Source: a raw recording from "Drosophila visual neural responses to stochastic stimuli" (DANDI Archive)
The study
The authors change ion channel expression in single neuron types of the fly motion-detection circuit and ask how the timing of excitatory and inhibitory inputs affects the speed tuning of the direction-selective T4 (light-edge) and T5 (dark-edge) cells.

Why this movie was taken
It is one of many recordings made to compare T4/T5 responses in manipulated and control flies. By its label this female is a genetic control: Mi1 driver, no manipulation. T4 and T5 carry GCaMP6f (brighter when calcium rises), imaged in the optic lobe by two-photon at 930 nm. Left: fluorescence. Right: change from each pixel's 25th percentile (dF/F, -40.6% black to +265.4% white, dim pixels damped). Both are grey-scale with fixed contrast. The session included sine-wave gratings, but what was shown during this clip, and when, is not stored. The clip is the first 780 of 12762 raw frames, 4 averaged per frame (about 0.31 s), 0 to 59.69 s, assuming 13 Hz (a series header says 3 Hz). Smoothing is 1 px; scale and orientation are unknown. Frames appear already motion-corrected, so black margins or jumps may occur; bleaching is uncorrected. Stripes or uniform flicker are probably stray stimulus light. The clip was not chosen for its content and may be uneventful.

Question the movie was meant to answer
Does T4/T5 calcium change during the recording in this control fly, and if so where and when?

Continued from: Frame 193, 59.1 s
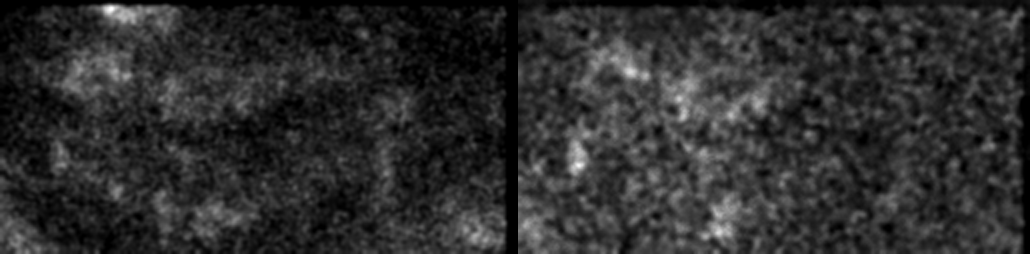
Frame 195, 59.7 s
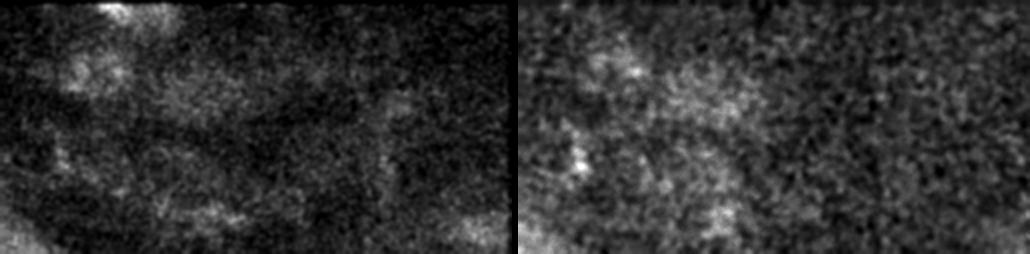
The third episode of T4/T5 activity stops advancing, and calcium stays raised in columns already recruited. In the first band, the separate foci of 59.1 s soften into a broad, diffuse signal by 59.7 s, with matching diffuse fluorescence and little change in overall strength. Across the gap, the branched cluster is still rising slowly and a weaker haze forms between it and the band. The lone site persists near 210% above rest and lengthens slightly, while the far side stays near noise. Sustained or repeated depolarisation, blurred by slow GCaMP6f decay, could spread the signal over many fine branches. The image margin shifts at 59.7 s, so tissue movement may explain part of the softening. The corner tissue brightens from 59.4 s in step with the cluster, as in the earlier episodes, so it does not by itself indicate movement.

The clip ends before this episode does, so its decline is not seen. T4/T5 calcium clearly changes in this control fly, locally and in recurring episodes, but direction or speed tuning cannot be judged without stimulus timing.

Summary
T4 and T5 compute motion direction from differently timed excitatory and inhibitory inputs. Depolarisation opens their calcium channels, and GCaMP6f reports the calcium entry. Here, activity came in a pattern repeating about every 24.6 s, with near-rest intervals of five to seven seconds between episodes.
- 0 to 2.5 s: a far-side patch, already active, peaked at 0.3 to 0.9 s and faded; it was not clearly active again.
- 8.3 to 27 s: the first band, beside the bright edge structure, and neurites across the gap rose together, peaked near 12.5 s and declined slowly. A lone site near the corner tissue stayed high from 8.9 to 24.3 s. At 24.0 to 25.5 s activity swept from the strand beside it to neurites next to the dark space.
- 33.2 to 50.5 s: the same places rose again and peaked near 35 s. The lone site stayed high to 48 s. At 46.8 to 48.0 s activity swept toward it, in the opposite direction to the first sweep.
- 57.2 to 59.7 s: a third episode began in the same place and was cut off.

A weak, uniform glow rose over all tissue after the first two onsets, fell during each later sweep and was rising again at the end. It is probably stray stimulus light.

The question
Yes: T4/T5 calcium changes, locally and repeatedly. Rises reach 100 to 300% above rest, far more than small sideways shifts could cause, while the far side stays near rest after the opening seconds. Two other Mi1 control flies start activity within about 1.6 s of the same clip times, so a shared stimulus very probably drives these episodes. The weakest evidence is the single-frame jump at 12.3 s and the streak at 32.9 s, where focus may have changed. Without stimulus records the movie cannot show what was displayed, direction or speed tuning, or whether T4 or T5 responded. All times assume 13 Hz; at 3 Hz they would be about four times longer, weakening the kinetic arguments.

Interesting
1. A rhythm shared between flies. Broad onsets came near 8.3, 33.2 and 57.2 s here and at similar times in other controls, which argues against purely spontaneous activity. Confidence is high that the rhythm is stimulus-locked, low about what the stimulus was. Test it by aligning the full recordings of all flies to recovered stimulus logs, and by imaging in darkness.

2. Rising and falling light. Onsets came as the glow grew and the sweeps at 24 and 47 s as it fell. Moving light edges driving T4, then dark edges driving T5, would fit; another laboratory begins T4/T5 recordings with bright and dark edges moving in four directions [PMC13211874]. The opposite sweep directions would then reflect opposite edge directions. Confidence is low. Test it with single edges of known polarity and direction, in flies labelling T4 or T5 alone.

3. A persistent local site. The lone site stayed 140 to 165% above rest for about 15 s in each full episode and fell as the glow faded. T4 and T5 hardly respond to full-field flashes in control flies [PMC13211874], so steady light is an unexpected cause; slow gratings, an unusually excitable branch or local spontaneous entry could also explain it. Confidence that it persists is high, in its cause low. Test it with volumetric imaging, a calcium-insensitive second label and dark controls.

